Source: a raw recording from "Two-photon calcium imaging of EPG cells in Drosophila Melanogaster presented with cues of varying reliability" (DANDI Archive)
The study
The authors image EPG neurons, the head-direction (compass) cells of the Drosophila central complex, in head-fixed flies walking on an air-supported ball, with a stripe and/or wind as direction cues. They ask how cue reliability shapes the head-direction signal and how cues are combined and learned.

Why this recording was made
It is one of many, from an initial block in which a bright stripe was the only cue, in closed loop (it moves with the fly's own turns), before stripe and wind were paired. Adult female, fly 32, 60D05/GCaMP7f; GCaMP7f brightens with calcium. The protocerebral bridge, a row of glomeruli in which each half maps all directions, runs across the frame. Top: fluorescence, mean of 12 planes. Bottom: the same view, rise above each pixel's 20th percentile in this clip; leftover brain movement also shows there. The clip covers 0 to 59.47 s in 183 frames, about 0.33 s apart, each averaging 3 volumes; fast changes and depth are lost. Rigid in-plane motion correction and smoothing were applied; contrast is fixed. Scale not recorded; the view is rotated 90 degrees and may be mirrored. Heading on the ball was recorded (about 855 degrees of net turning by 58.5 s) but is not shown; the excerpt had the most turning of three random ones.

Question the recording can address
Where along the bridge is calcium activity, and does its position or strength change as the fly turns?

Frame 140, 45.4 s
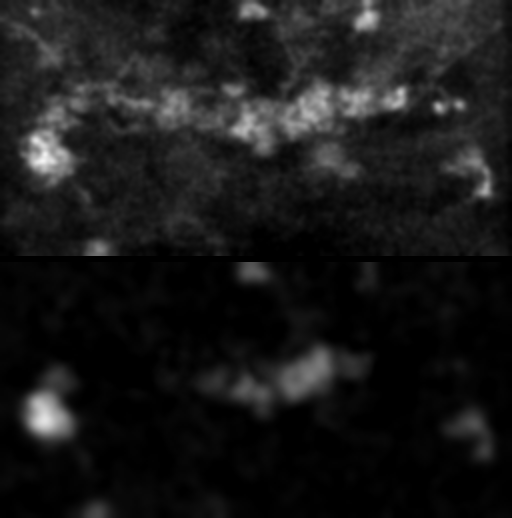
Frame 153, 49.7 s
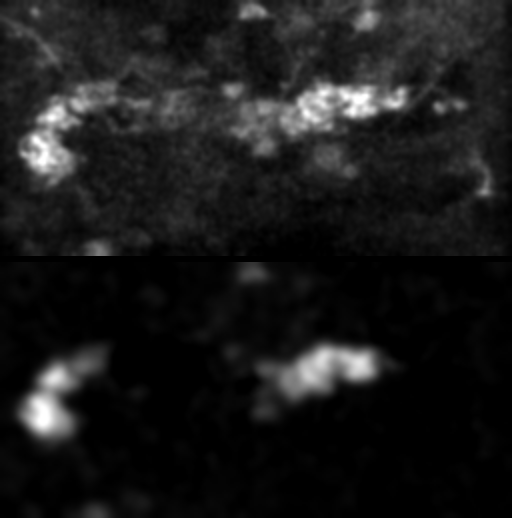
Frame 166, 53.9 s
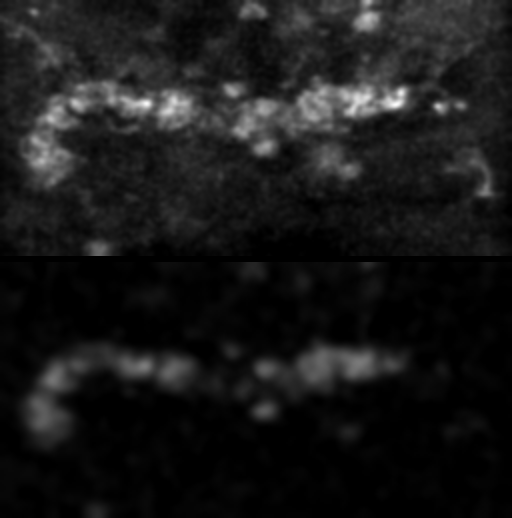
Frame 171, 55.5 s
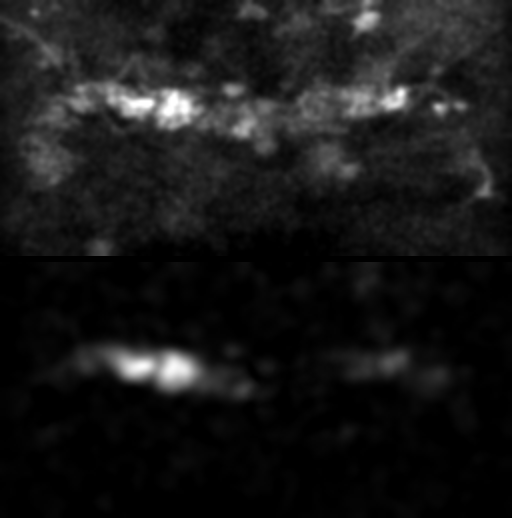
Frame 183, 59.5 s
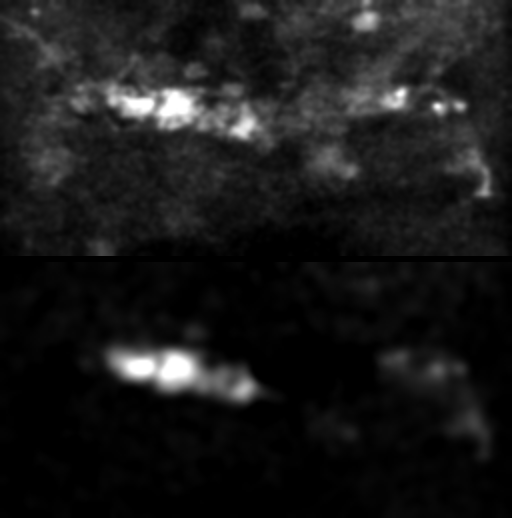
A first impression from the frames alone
A second dissolve-and-re-form event moves the bump against the fly's turn and restores the earlier compass alignment. Frames: a tip-and-arch bump at 52.6 s becomes a low plateau from tip to central glomeruli at 53.9-54.2 s, then a strong bump on the central glomeruli at 55.5 s. Ball record (notes): the fly turned back about 35 degrees while the bump went about two glomeruli onward. Inference: the bump is relocated by competition between an old and a new heading, perhaps because the stripe re-anchors a lagging compass. The old position fades while the new one grows, which differs from the continuous seam crossing at 43-45 s. This looks like a correction of accumulated error by a jump rather than a slide.

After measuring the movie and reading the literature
Fly compass signal spreads, re-forms, nears earlier alignment
In one event in one fly, a compass signal that had lagged further and further behind the turning animal spread out and re-formed about a third of a turn away, back near its earlier alignment; but only one of the three such spreading events found in six recordings did this, and whether the visual stripe caused it is untested.

Compass (EPG) neurons in the fly's protocerebral bridge carry a bump of activity that should turn with the animal. The first reader proposed that near 54 s the bump dissolved and re-formed, against the fly's turn, restoring an earlier alignment. The decisive test, full-rate stripe position over many events with a dark control, cannot be run on these clips.

What is seen is one event in one fly. Through 53.6 s activity sat on the tip and arch of one half and the medial to middle glomeruli of the other. In frames 166-169 it became a low plateau over most of the bridge, and by frame 171 a bump stood on the central glomeruli. Vector strength fell to 0.14 of its median while mean bridge signal stayed at 0.83 or more. Landmarks above the bridge were still. Only 2 of 7 large shifts in the clip look like this; one of similar size at 37.6 s slid without loss. Averaging three volumes into 0.33 s, with calcium decay, would lengthen the overlap but gives too shallow a dip in simulation. Whether two bumps coexist or activity is diffuse is not settled.

The bump had under-followed a long turn, -339 against -489 deg. Its offset grew from 60 deg at 48 s to about 120 at 52.5 s and 150 or more at 54 s, then fell to about 15 at 55.5 s and near zero later. Heading meanwhile went +35 deg and the bump -109 deg. Lags of up to 1.5 s do not remove this. So the reader's prediction held at 1.5 s resolution.

The cause is untested, and the counts speak against a dependable correction. By one fixed rule, six clips hold three plateau relocations among 27 large shifts, and only this one restored alignment. The earlier one in this clip, at nearly the same heading, left the compass 50-90 deg off for about 12 s. The third, in another fly, overshot its turn by about 100 deg. A wind-only event I first counted failed the test and is withdrawn. A chance landing this good has an 11-21% probability. I put stripe-driven re-anchoring at about 40% and an unstable bump landing by luck at about 40%.

The excerpt is one minute chosen for most turning, so frequencies do not generalise. The source paper uses long-window offset statistics and imposed cue shifts; I found no analysis of such events in the passages read. The nearest paper I opened, on mouse head-direction resets with changing network gain, and a suggestion that weak fly bumps permit large moves, make this a single new example of a known kind.

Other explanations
(a) Loss of bump stability: a spread bump re-forms where noise or weak input puts it, and landing near the old alignment is luck. For: 2 of 3 plateaus land badly; chance landing is 11-21%. Against: this landing is within about 20 deg of a value held earlier, after a long lag. About 40%.
(b) Unseen fast turn between the 1.5 s samples. For: heading is coarse. Against: a turn out and back would have had to move the bump one way only; robust to lags of 0-1.5 s. About 8%.
(c) Slide blurred by 0.33 s averaging and calcium decay. Against: simulated minimum 0.58 for 110 deg (0.26 even for 150 deg) against 0.14 on the like-for-like metric; plateau lasts about four frames; real slide at 37.6 s has no dip. For: decay of the old bump must lengthen the overlap. About 7%.
(d) Brain motion, dimming or display. Against: still landmarks, no brightness step, mean bridge signal kept. About 3%.
(e) A trigger at one stripe position, for instance the missing top-row panel on the fly's right. For: both plateaus near 236-239 deg. Against: several other crossings of that heading have none, and the landing offsets differ by about 100 deg; absolute stripe azimuth is unknown. Could act with the main account or (a).
The remaining about 2% is for causes not listed.

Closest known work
Nearest opened: PMC10060160 (Ajabi 2023; keyword passages). Mouse HD population resets after imposed cue shifts; network gain covaries with reset speed, and lower gain goes with drift. Same: change in population vector radius around realignment to a landmark. Differs: species, imposed cue removal and shift. Left as new: only a single apparently spontaneous example in a fly with the cue always on.
PMC5440168 (Turner-Evans 2017; passages): low-frequency shifts between EPG bump and heading in darkness; cites cue jumps resetting the bump; suggests reduced bump amplitude destabilises the compass and permits large moves, the same idea as rival (a).
PMC12321575 (source; passages): imposed cue shifts, variable offset accuracy, bump width; no single-event analysis found.
PMC9729112 (passages): dopamine-related abrupt remapping of preferred cue position, distinct from slow drift; induced, and changes the map.
PMC12724720 (passages): bump-cue offset steady with a cue, drifting in the dark; EL and EPG phases deviate mostly when vector strength is small.
PMC13450861 (keyword only, no match).
From memory, not opened: Kim et al. 2017, on locally driven EPG bumps that jump or flow.

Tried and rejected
Withdrawn after re-testing: my earlier reading of rec_15981943 (same fly, wind only, about 34-35 s) as a plateau relocation. Vector strength there fell only to 0.55, a start/end mixture fits badly (residual up to 1.40, against 0.32 for a passing bump plus pedestal), so it is a fast passage, not this kind of event. In rec_15981997 the start/end mixture also fits no better than a bump plus pedestal in most frames.
Brain motion, brightness step, duplicates: none. Calcium-filtered slide: dip too shallow. Lag: best 0.25-0.5 s, mismatch remains. Stripe-position trigger: only a lead.
Removing the second step lowers overall alignment from 0.62 to 0.52, but removing the first, misaligning step lowers it further, to 0.36, because all later phases shift; so this test does not separate a correction from a wandering offset.
rec_15982014 has a noisy phase that runs away, so it is uninformative; rec_15981923 has a long dimming while still; rec_15981937 has one brief dip with a 57 deg shift, below the rule.

